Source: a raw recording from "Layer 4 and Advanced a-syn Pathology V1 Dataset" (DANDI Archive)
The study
Alpha-synuclein preformed fibrils, which seed Lewy-like aggregates, were injected into mouse primary visual cortex (V1), and neuronal calcium was imaged there in vivo: in layer 4 at 3-6 months (Scnn1a-Cre:GCaMP8s mice) and at an advanced stage at 11-13 months (Thy1-jRGECO1a mice).

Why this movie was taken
It is one of many recordings collected to follow cortical activity; nobody chose it for what it shows. It is a spontaneous activity run in live Thy1-jRGECO1a mouse 1223, 12 months after injection; the file does not say whether this mouse got fibrils or was a control. Two-photon imaging of jRGECO1a, a red calcium indicator in excitatory neurons that brightens when they fire; it does not label aggregates. Left: fluorescence, fixed contrast. Right: same field, rise above each pixel's 30th percentile in this clip (dF/F), black 0% to white +29%; fine speckle is noise and embossed edges are tissue motion. The clip is 150 frames over 59.6 s, 0.4 s apart, an excerpt (raw frames 2332-2931 of 3000, 10 per second). Four raw frames are averaged per frame, then rigidly aligned and smoothed in time and space, so brief or weak events are blunted. No bleaching correction. Scale not recorded; the picture may be rotated or mirrored.

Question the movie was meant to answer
What spontaneous calcium activity, if any, do excitatory neurons in this V1 field show, where and when, and does it involve single cells or many together?

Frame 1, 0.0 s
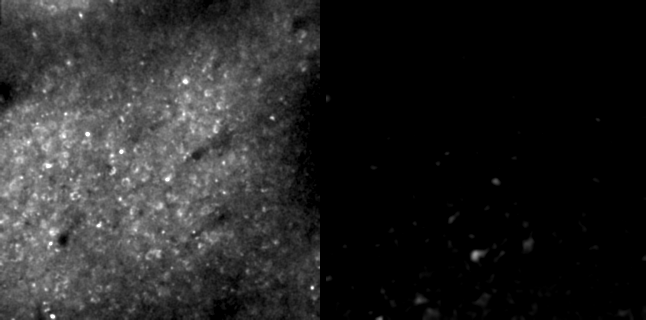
This is a patch of mouse primary visual cortex, where excitatory neurons share a dense mesh of dendrites and axons, the neuropil. When such a neuron spikes, voltage-gated channels admit calcium, which binds jRGECO1a and brightens the cell; buffers and pumps then clear it quickly. In other Thy1-jRGECO1a mice the signal halves within about 0.1-0.2 s after the last response (PMC6181368), so a site that stays bright for a second or more implies repeated spiking. Many cell bodies appear as small rings because the indicator fills the cytoplasm and largely spares the nucleus. The compact, filled bright spots are more ambiguous: they may be overfilled cells or indicator accumulated in lysosomes, as known in these mouse lines (PMC6181368), so resting brightness is not activity. Dark gaps and streaks are probably blood vessels or their shadows.

With no imposed stimulus, the run probes ongoing firing, driven by recurrent circuits and brain state. Alpha-synuclein aggregates could disturb that through synaptic loss or altered excitability, but this animal's treatment is unknown and aggregates are unlabelled.

At this moment the network is mostly quiet. Calcium is raised at only a few scattered, roughly soma-sized sites, strongest in one cell-like spot in the lower half, with a weaker isolated one above it, while the surrounding neuropil is at or below baseline. That suggests sparse, individual activity rather than a shared event, though one frame cannot show whether these signals are rising or decaying.

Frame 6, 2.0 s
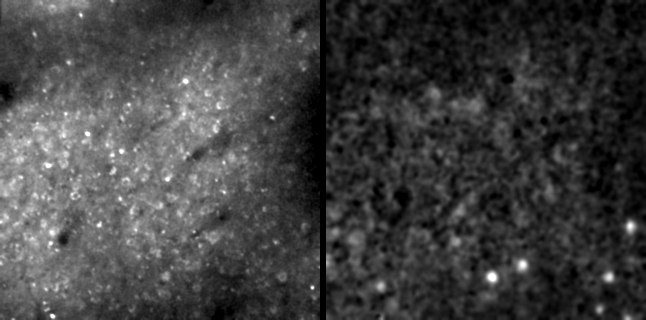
Calcium builds up in a handful of individual excitatory neurons. In the lower part of the field, several well-separated cells emerge by about 0.8-1.6 s, and by 2.0 s four of them, two neighbours and two cells toward one side, are 30-45% above baseline relative to the tissue around them. At least two are ring-shaped somata that brighten in place. Repeated spiking could do this, with calcium entering faster than it is cleared. The site brightest at first fades by about 1.2 s, and another near the lower edge peaks near 0.8 s and then disappears.

The whole field also rises by roughly 10% between 0 and 2.0 s. Fine detail in the tissue softens by only a few per cent near 1.6 s and is back by 2.0 s, while the four cells are still bright, so a change of depth explains neither rise well. Compact bright spots do not brighten in step with the background, as they would if the laser or detector had changed. Shared neuropil calcium is therefore the better reading of the diffuse rise, with stray light not excluded.

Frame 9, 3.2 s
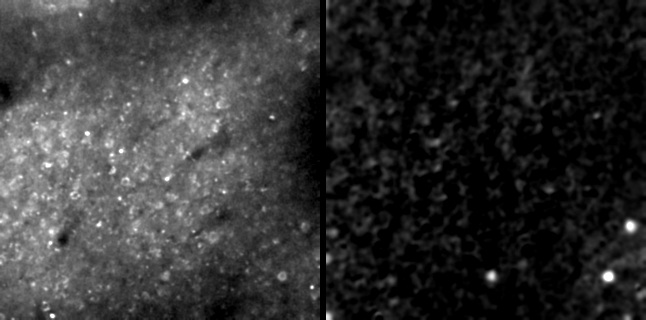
The active excitatory neurons are separating in time, which looks more like independent firing than one shared event. Of the two neighbours, one loses its signal between 2.0 and 3.2 s, falling in steps from about 34% to 11%, as expected when spiking tapers off and calcium is cleared. The other peaks at 2.4 s and then eases only slightly, to about 30%. The two cells toward one side stay high, and the lower of them has doubled since 2.0 s. Its cytoplasmic ring also stands out more in the fluorescence view, so this signal comes from a cell body. Signals this long must reflect continued or repeated spiking, because one isolated spike would fade within a fraction of a second.

Meanwhile the weak field-wide signal drops, mostly between 2.4 and 3.2 s, without any matching loss of fine detail in the tissue, so neuropil activity is probably subsiding. The bright cells outlast that drop, which shows that they do not simply follow the background.

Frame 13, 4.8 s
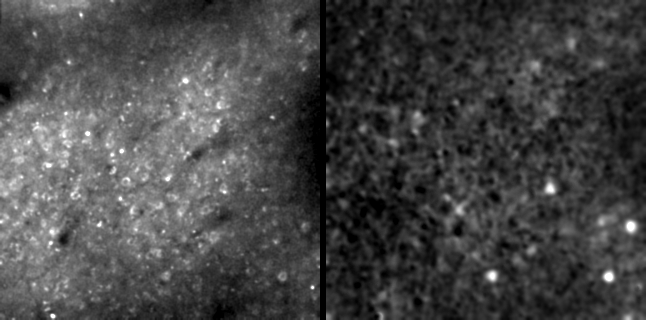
Three excitatory neurons hold high calcium while another cell joins late. The two cells toward one side stay strongly raised, one steady near 60-67% and the lower one peaking at 3.6 s before dipping by about a third at 4.4-4.8 s; the surviving member of the neighbouring pair holds at about 25-30%, so the dimming I noted earlier did not continue into a full decay. Because jRGECO1a falls well within a second once spiking stops, these plateaus suggest ongoing firing. The cells change independently of one another and their rings brighten in place among neighbouring spots that do not change, which argues against a lasting focus change.

The new cell, above and between these, is faint until 4.4 s and jumps by 4.8 s, as expected for a fresh burst of spikes. A weak rise spreads across the field in the same step, with several fainter spots. The tissue slides sideways by less than half of one image pixel, enough for paired bright-and-dark edges and perhaps some of the fainter spots, but its fine detail does not fade, so shared neuropil activation is the likelier source of the diffuse rise.

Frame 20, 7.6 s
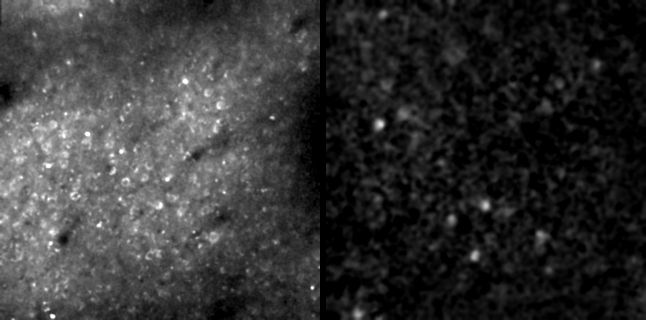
The active set turns over almost completely. The late cell peaks at 5.2 s, a further one brightens beside the two side cells and peaks at 5.6 s, and the lower side cell surges again to about 76%. Between 5.6 and 6.4 s all of these fall steeply, leaving faint remnants that fade by 6.8-7.2 s. A change of imaging depth explains this poorly, because neighbouring fixed spots and the fine detail of the tissue stay as sharp as before; only a sideways slip of less than half of one pixel accompanies it. The cells more probably stop spiking at nearly the same time, and the strong field-wide rise that peaked at 5.2 s is subsiding too, as if a shared input were withdrawn.

Within the new set, timing is staggered, which suits individual firing. One upper cell is bright at 6.4 s and gone by 7.2 s; another rises at 6.8 s and persists; a third, matching a bright central soma, emerges between 7.2 and 7.6 s. A lower site outlasts the first and then weakens. The diffuse signal lifts once more at 6.8 s and falls by 7.6 s, probably as neuropil activity rather than as a travelling wave, since no direction of spread is visible.

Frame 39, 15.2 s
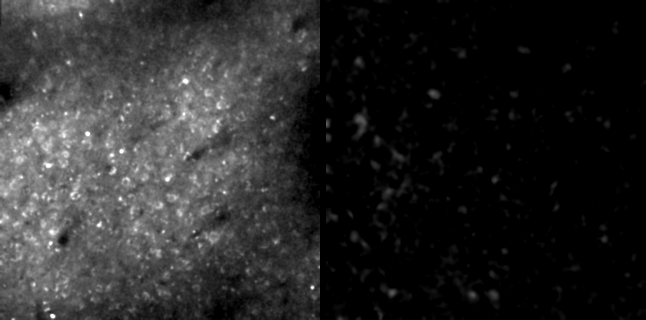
Excitatory neurons take turns here, with calcium rising in one or a few cells at a time, as expected from sparse firing. One central cell outlasts most of the set seen at 7.6 s, stays high at 8.8 s and is back near baseline by 9.6-10.0 s, when hardly any cell is active and the diffuse signal is low too, a real lull. The upper cell that fired at 6.4 s, visible as a ring-shaped soma, fires again, rising after 10.8 s, strongest at 11.2-11.6 s and near baseline by 12.4 s. An upper-corner site is weak at 8.8 s, absent at 10.0 and 11.2 s, then strong at 12.8 s, suggesting a renewed burst. Two other cells are raised at 14.0 s and down by 15.2 s; the lower one is the same neuron that held its signal from 2.0 to 5.6 s, so it has fired a second, separate burst.

The whole field lifts weakly at 11.2 s, remains raised mainly in its lower half at 12.8 s, then falls. Fine detail is not lost during the lift, so shared neuropil activity is the likelier cause. By 15.2 s strong somatic signals are absent, though the darker background could hide weak firing.

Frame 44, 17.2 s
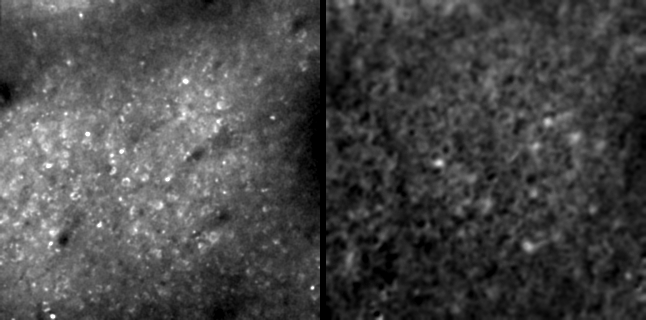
Excitatory neurons resume sparse firing after the lull, one small group replacing another within about a second. One cell near the lower edge and two upper ones show raised calcium by 15.6 s and stay up at 16.0 s, but have largely faded by 16.4 s, as expected when calcium clears after a brief burst. Three others then take over: one in mid-field beside a bright soma, one farther across, and the ring-shaped central soma that fired at 8 s, faint again at 16.0 s. All three are strong at 16.8 s; by 17.2 s the last has mostly faded while the other two persist. This staggering fits individual firing better than a synchronous burst.

At 17.2 s a weak rise spreads over most of the field as additional cell-sized spots appear. The tissue is slipping sideways by a fraction of one pixel, which can blur vessel streaks and rings slightly, so those late onsets are provisional. The fixed pattern of cells and spots loses less than 1% of its contrast while the diffuse signal gains about 6%, however, so shared neuropil activity is likelier than a depth shift.

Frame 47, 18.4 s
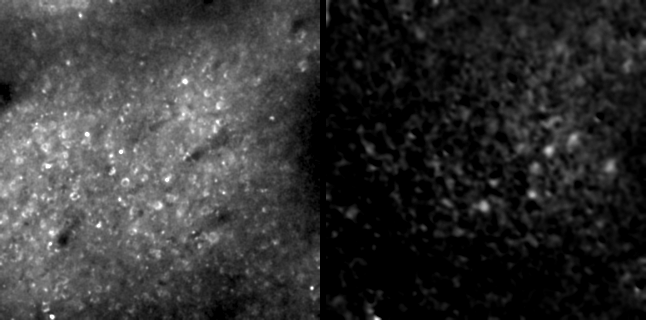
Individual excitatory neurons keep handing over activity, while the weak field-wide rise proves brief. The mid-field cell that was strong at 17.2 s fades progressively and is near baseline by 18.4 s, as expected when calcium clears as spiking tapers off. A close neighbour is raised at 17.6 and 18.0 s, then fades too. The cell in the lower part of the field is already weak by 17.6 s. On the far side, one cell peaks around 17.6 to 18.0 s and declines as others nearby become clear at 18.4 s. One late signal, lower and more central, is the ring-shaped soma already active at 16.8 s, firing again. These staggered onsets during a falling background favour separate firing, although nearby cells could share input.

The field-wide signal is highest at 17.6 s, then drops, first in the lower field and then across most of the rest. A sideways slip of up to half of one pixel produces the paired bright-and-dark edges, but the tissue is no less in focus at the peak than after it, so the drop more probably reflects subsiding neuropil activity than returning focus.

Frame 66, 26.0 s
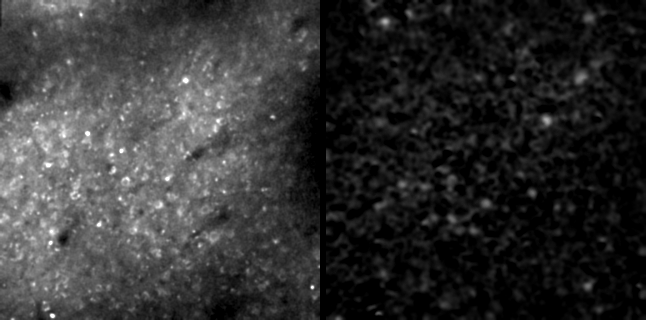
Several excitatory neurons now produce strong, isolated calcium surges, each while the surrounding background is low, so spiking explains them well. A far-side soma that was appearing at 18.4 s rises to about 40% at 18.8 s and fires again at 21.2-21.6 s. The central ring-shaped soma is raised at 18.8-19.2 s, weaker at 19.6-20.0 s, then surges at 20.8 s, brightening the whole cell in raw fluorescence too. Its signal is gone by 22.4 s, as expected when a burst of spikes ends and calcium is cleared. At 24.8 s two widely separated cells are strongly raised, both visible as somata, and both are down by 26.0 s. One was already weakly raised at 23.6 s and clearly so at 24.0 s, the other only from 24.4 s, so their overlap may be chance rather than synchrony.

Weaker cells continue to take turns. An upper cell active at 20.8 s is raised again at 25.6-26.0 s, as is the central one, faintly, suggesting renewed firing. The diffuse lifts at 19.6 and 22.0-22.4 s accompany only modest somatic signals; fine detail holds through them, so neuropil activity is likelier than tissue motion.

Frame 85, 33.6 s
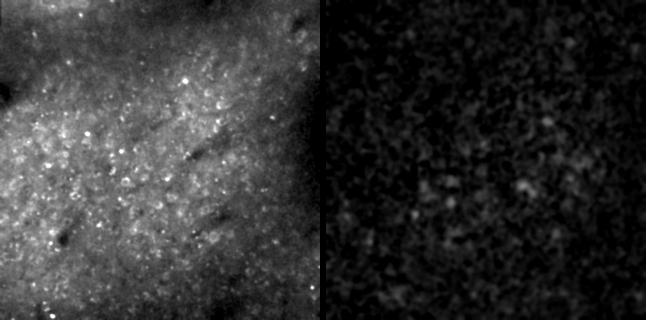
Spontaneous firing stays sparse, then falls to a true lull and resumes. One cell surges at 26.4 s, and with a newly active neighbour forms a close pair in the scattered set raised at 27.2 s, although the background has fallen. Most have cleared by 28.4 s, consistent with short bursts. The central neuron faintly raised at 26.0 s builds to a fresh peak at 28.0 s and drops out by 28.8 s. At 28.8-29.2 s no somatic signal stands out anywhere and the diffuse signal is at its lowest of this interval, so cells and neuropil seem to fall quiet together, though weak firing could be hidden.

Different cells are raised at 30.8-31.2 s, and at 32.4 s the set is largely new. The upper neuron active at 20.8 and 26.0 s is strong again from 32.4 to 33.2 s and fading at 33.6 s, after several seconds near baseline, which supports recurrent bursting in one cell. The first member of the 27.2 s pair also fires again at 32.8-33.2 s.

The diffuse signal lifts briefly at 30.8-31.2 s and again at 32.4 s. Brain-state-linked neuropil input could drive both lull and lifts; the fixed texture of the tissue also strengthens during the first lift, so part of it may be a brightness or focus change.

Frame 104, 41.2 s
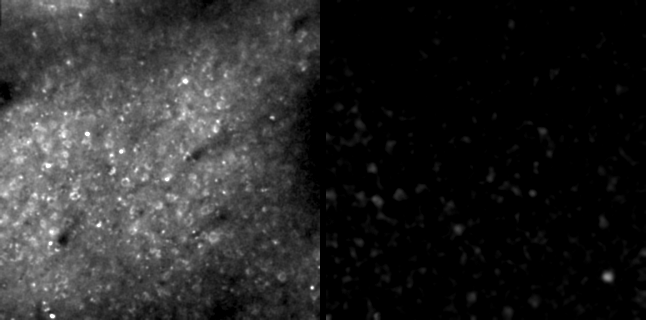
Excitatory neurons keep firing sparsely, with the active set largely replaced at each sampled time. Two well-separated upper cells are strongly raised at 34.8 s, then gone by 36.0 s, when different upper and mid-field cells have weaker signals; this fits brief bursts followed by calcium clearance. One of the pair is the upper neuron that fired at 6.4 and 11.2 s. After only a few modest signals at 37.6 s, a lower and a central cell are strong at 38.8 s and both clear by 40.0 s; the lower one is the neuron active at 2.0-5.6 and 14.0 s. A lower cell near the far side is raised at 40.0 s, peaks at 40.8 s at nearly 40% and is already declining at 41.2 s. It is the ring-shaped soma that held the longest plateau at 2-6 s, now firing on its own.

The diffuse signal changes place: lower corner at 34.8 s, one side at 37.6 s, the opposite side at 38.8 s, then an upper-central band at 40.0 s. The tissue is at its steadiest here, with almost no sideways slip and no loss of detail, so local neuropil activity is more likely than shifting focus, although no clear direction of travel emerges. By 41.2 s it is nearly gone, which could hide weak firing.

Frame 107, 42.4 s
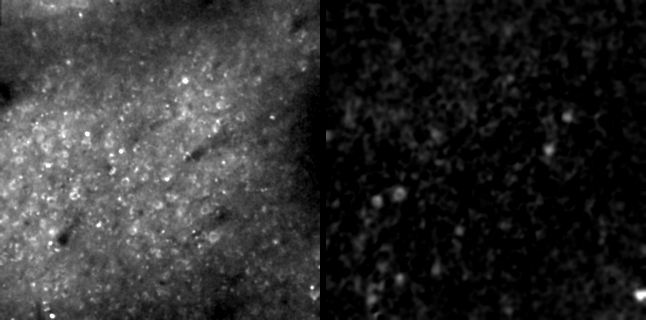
A small set of excitatory neurons becomes active together while the surrounding neuropil is near its lowest, which favours firing over a general brightening. Two neighbouring somata, already faintly raised at 41.2 s, strengthen at 41.6 s, as does a distant upper cell. All three remain raised through 42.4 s, although the larger neighbour peaks at 42.0 s and is already declining, as expected once its burst ends. Its signal forms a ring around a dim centre, as expected for calcium reported from cytoplasm around a nucleus. Their overlap could reflect shared input or chance.

A lower cell joins at 42.0 s and another upper one at 42.4 s. The strongest surge comes from a triangular, pyramidal-looking cell body at the field's edge, which is faint at 42.0 s and about a third above baseline at 42.4 s. It brightens in place beside a compact bright spot that keeps its position, so this is a neuron firing rather than edge motion.

The lower far-side cell falls from its 40.8 s peak to about 9% at 41.6 s and near baseline at 42.0 s, a normal clearance time for this indicator. The diffuse rise at 42.4 s, mainly in the upper field, is probably neuropil activity, since the tissue stays still and sharp.

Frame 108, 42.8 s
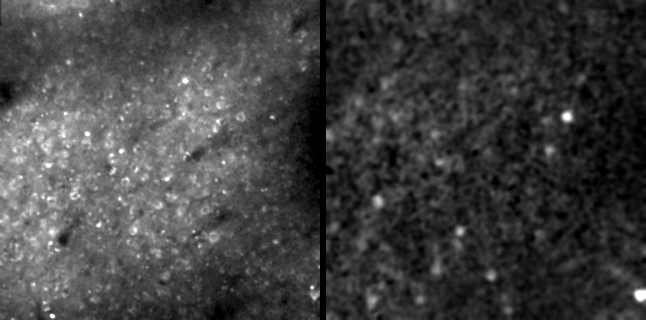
The previously coactive excitatory neurons part ways here. The larger, ring-shaped neighbour completes its decline, about 21%, 14% and 5% at 42.0, 42.4 and 42.8 s, while the smaller one beside it stays raised, and a lower cell also fades. Such a stepwise fall against a rising background fits spiking that has ended, with its calcium being cleared.

Other neurons rise. One upper cell brightens sharply while its close neighbour does not, and a lower central cell strengthens, the same one that fired at 38.8 s, as expected if each fires on its own. A new lower site appears. The triangular soma at the edge climbs to about 55% above baseline while the bright spot next to it stays put, so continued spiking is the best reading there.

The diffuse rise, mainly in the upper field before, now spans most of the tissue, about 8% since 42.0 s. The fixed texture of cells and spots neither shifts nor blurs and does not brighten with it, so a change of depth or of laser brightness is unlikely; shared neuropil input is the better explanation. Small new spots within it remain provisional.

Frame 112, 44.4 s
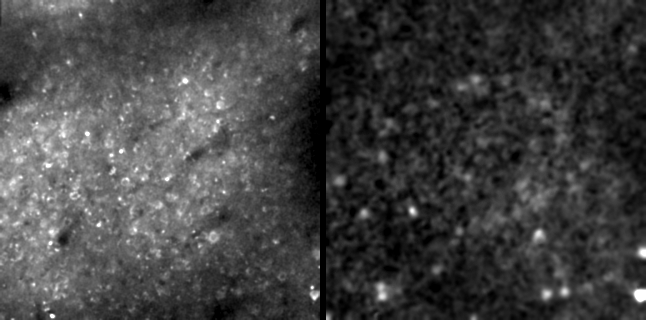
Excitatory neurons hand firing over again. The upper cell that surged at 42.8 s is nearly gone by 43.6 s. The lower central cell peaks at 43.2 s, weakens at 43.6 s and disappears by 44.0 s, a rise and fall that fits a brief burst followed by calcium clearance. As these fade, a mid-field cell and a close lower pair, all faint at 43.6 s, become strong at 44.0 s. A ring-shaped soma and two cells below it strengthen later, by 44.4 s. The paired onsets could reflect shared input, especially as the diffuse signal rises with them.

That signal bottoms out at 43.6 s, then returns as a blotchy patch among the vessels above the ring-shaped soma. With the tissue still, local neuropil activity is the likelier source.

The triangular edge soma dips to about 30% at 43.2-43.6 s and surges again to 85% by 44.4 s, a second burst. A round cell body beside it joins from 43.6 s and peaks at 44.0 s, and a cell cut off by the far corner of the field peaks at 43.6 s. Their different time courses, around spots that do not move, show separate firing rather than edge motion.

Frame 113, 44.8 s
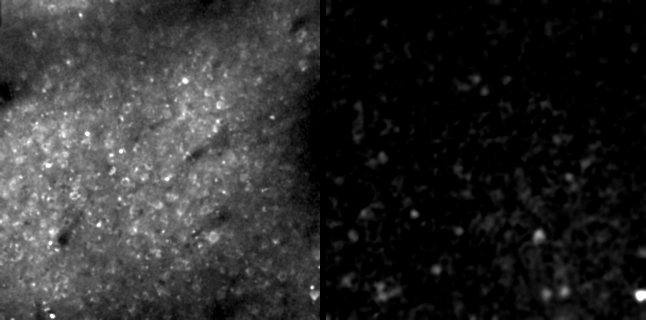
The diffuse signal collapses across nearly the whole field within 0.4 s, leaving a few excitatory neurons with raised calcium. The ring-shaped soma and the two cells below it dim roughly as much as their surroundings, so they still stand out. That favours continued spiking or calcium still being cleared in these cells over a mere lift from the background. The ring-shaped soma's signal is stronger on one side, though, so a small shift of the cell could add to it.

The mid-field cell and the close lower pair lose more than the background does. Their bursts have probably ended; this indicator can lose most of its signal within 0.4 s once spiking stops.

The blotchy patch above the ring-shaped soma shrinks to faint remnants. One abrupt drop shared across the field is consistent with neuropil input ending, since the tissue neither moves nor loses detail and compact bright spots do not dim in proportion, as they would with a brightness shift. Stray light is not excluded. At the edge, the round soma returns almost to baseline while the triangular one falls from about 85% to 50%, two neurons ending their bursts at different times.

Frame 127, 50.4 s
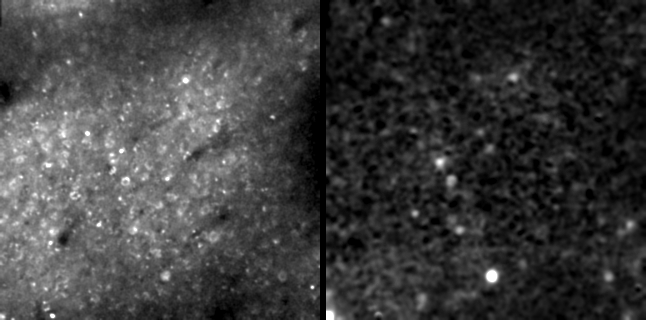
One lower excitatory neuron produces the strongest surge of any cell well inside the field since the first seconds. It is near baseline at 48.4-49.2 s, clear at 49.6 s and at its peak, some 65% above its surroundings, at 50.4 s, when its soma also stands out in raw fluorescence. This rise began before the background lifted, so a growing burst of spikes is likely. It is the same neuron that fired at 2.0-5.6, 14.0, 38.8 and 43.2 s, so it bursts repeatedly at irregular intervals.

Before this, activity passed between small sets of cells. The earlier ring-shaped soma weakens by 45.6 s despite a brighter background, as expected once calcium clears. Several upper far-side cells and two on the opposite side are raised then; one from each group outlasts the drop in background at 46.8 s, and the upper one is still strong at 47.6 s. A lower pair peaks then and fades by 48.4 s, perhaps sharing input.

At 50.4 s two mid-field somata brighten amid a speckled, field-wide lift; a slight sideways slip may add to these. A cell cut off by the lower corner, active at 43.6 s, also surges from 49.6 s and roughly doubles its fluorescence while nearby spots stay put, overlapping the strong lower neuron.

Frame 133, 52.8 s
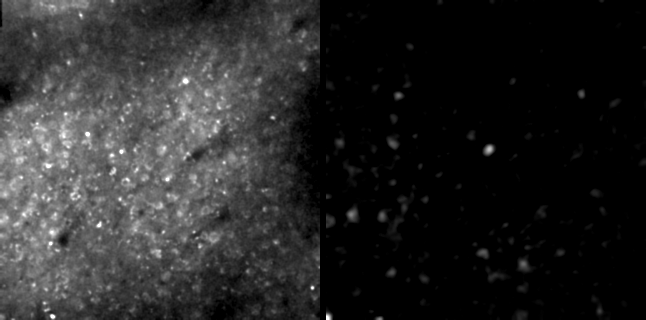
Two excitatory neurons give strong calcium surges in succession. The lower cell stays intense through 50.8 s, then dims over about 0.8 s to a faint trace at 51.6 s while its surroundings change little. A fall this gradual, slower than the indicator alone, suggests that spiking tapered off. It is moderately raised again at 52.0 s, probably from renewed firing. A central cell appears at 51.6 s and is intense by 52.0 s, its soma brightening in raw fluorescence without a general rise, so a burst of spikes is likely.

Weaker cells turn over too: a mid-field soma and its neighbour fade by 51.2 s, and a lower-corner cell is active only around 51.2-51.6 s. Then several cells on one side strengthen together by 52.4 s with a few elsewhere, about a dozen in all, one of the largest coactive sets of the clip so far. Shared input is plausible, although the tissue is slipping slightly sideways.

At 52.8 s the background collapses everywhere within 0.4 s. Fine detail changes little, so this looks more like shared neuropil activity ending than a loss of focus. The central cell dims to about half, and it and the side group still stand out, showing calcium remains raised.

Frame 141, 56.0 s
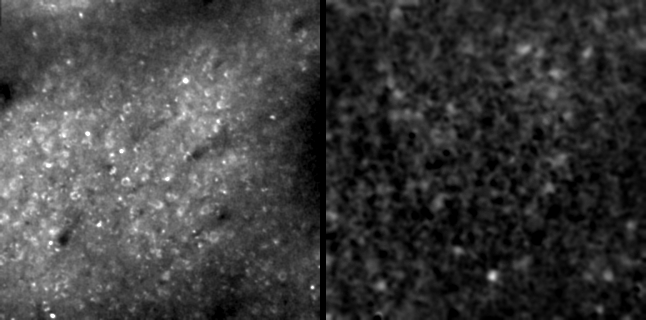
Excitatory neurons in the lower field become active in a loose group, one of the better candidates for shared firing. First the field falls almost silent: the central cell drops from 24% to 9% above its surroundings by 53.2 s, an ordinary clearance after its burst. One lower cell and its close neighbour stay faintly visible. By 54.0 s that cell and several well-separated others are strongly raised, amid a diffuse lift confined mainly to the lower half, and a ring-shaped soma at the field's edge brightens with them. At 54.4 s the diffuse signal shrinks, yet most of these cells stay bright, favouring spiking, perhaps from common input. Several belong to the lower set that was active in the first 2.4 s. Fixed structures around them do not take on the same appearance at the two times, which argues against the tissue simply returning to one position.

Nearly everything collapses at 54.8 s, leaving faint remnants in three cells, so neuropil and cells seem to fall quiet together. A lower central neuron, the one that surged at 50.4 s, then rises by 55.6 s and strengthens by 56.0 s, probably fresh firing. The field-wide lift of about 10% that accompanies it comes with a slight sideways slip but little change in texture, so neuropil activity is likelier than another depth shift.

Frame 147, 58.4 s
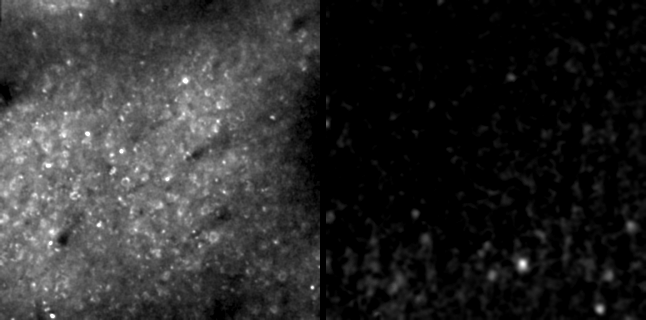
Excitatory neurons again pass firing along in short, staggered bursts, and two adjacent lower cells show it best. The lower central neuron stays strong through 56.8 s, then fades over about 0.8 s to a weak trace, as expected when spiking tapers off and calcium is cleared. Its close neighbour holds a modest signal from 56.8 s, surges by 58.0 s and intensifies at 58.4 s as the background collapses, so renewed spiking is likely. This opposite behaviour so close together argues against a shared focus shift. It is not a fixed rivalry, because the same two cells rose together at 1.2-2.0 s.

Elsewhere, a mid-field cell and one near the far side, the cell that held a plateau at 2-5.6 s, peak around 56.8-57.2 s. An upper neuron then spikes sharply at 57.6 s within a faint halo, possibly local neuropil or out-of-focus processes, and is gone by 58.4 s; a less intense nearby cell rises with it, perhaps through shared input. A lower-corner cell joins from 58.0 s.

The stripes at 57.6 s are an imaging artefact, not neuropil. The diffuse loss from the upper field at 58.4 s happens without any loss of detail and could be neuropil activity subsiding there, with no wave visible.

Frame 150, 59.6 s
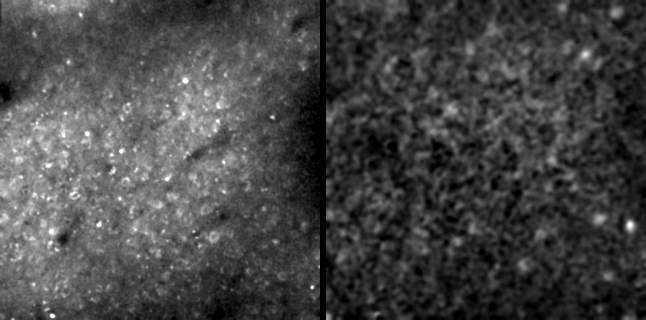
Excitatory neurons hand firing over once more. The lower neuron that was surging at 58.4 s dims stepwise to a faint trace by 59.6 s, even as its surroundings brighten, so its burst has probably ended and calcium is being cleared. A lower-corner cell loses its signal sooner, by 59.2 s. Meanwhile the far-side cell of 57.2 s, still raised at 58.4 s, strengthens again until 59.6 s. It holds up at 58.8 s while nearly all the background is dark, which favours continued spiking, though the later lift may add to its size. An upper cell is faint at 59.2 s and strong at 59.6 s; it rises with the background, so its onset is provisional.

The diffuse signal returns first in the upper field, then almost everywhere, gaining about 7% between 58.8 and 59.6 s. The tissue does not soften as it does so, which favours neuropil input over a depth shift, although the last frame is noisier. Over the whole clip, sparse, staggered single-cell firing is the best-supported activity, riding on weak field-wide fluctuations that are probably neuropil calcium; no large synchronous burst of cell bodies occurs.

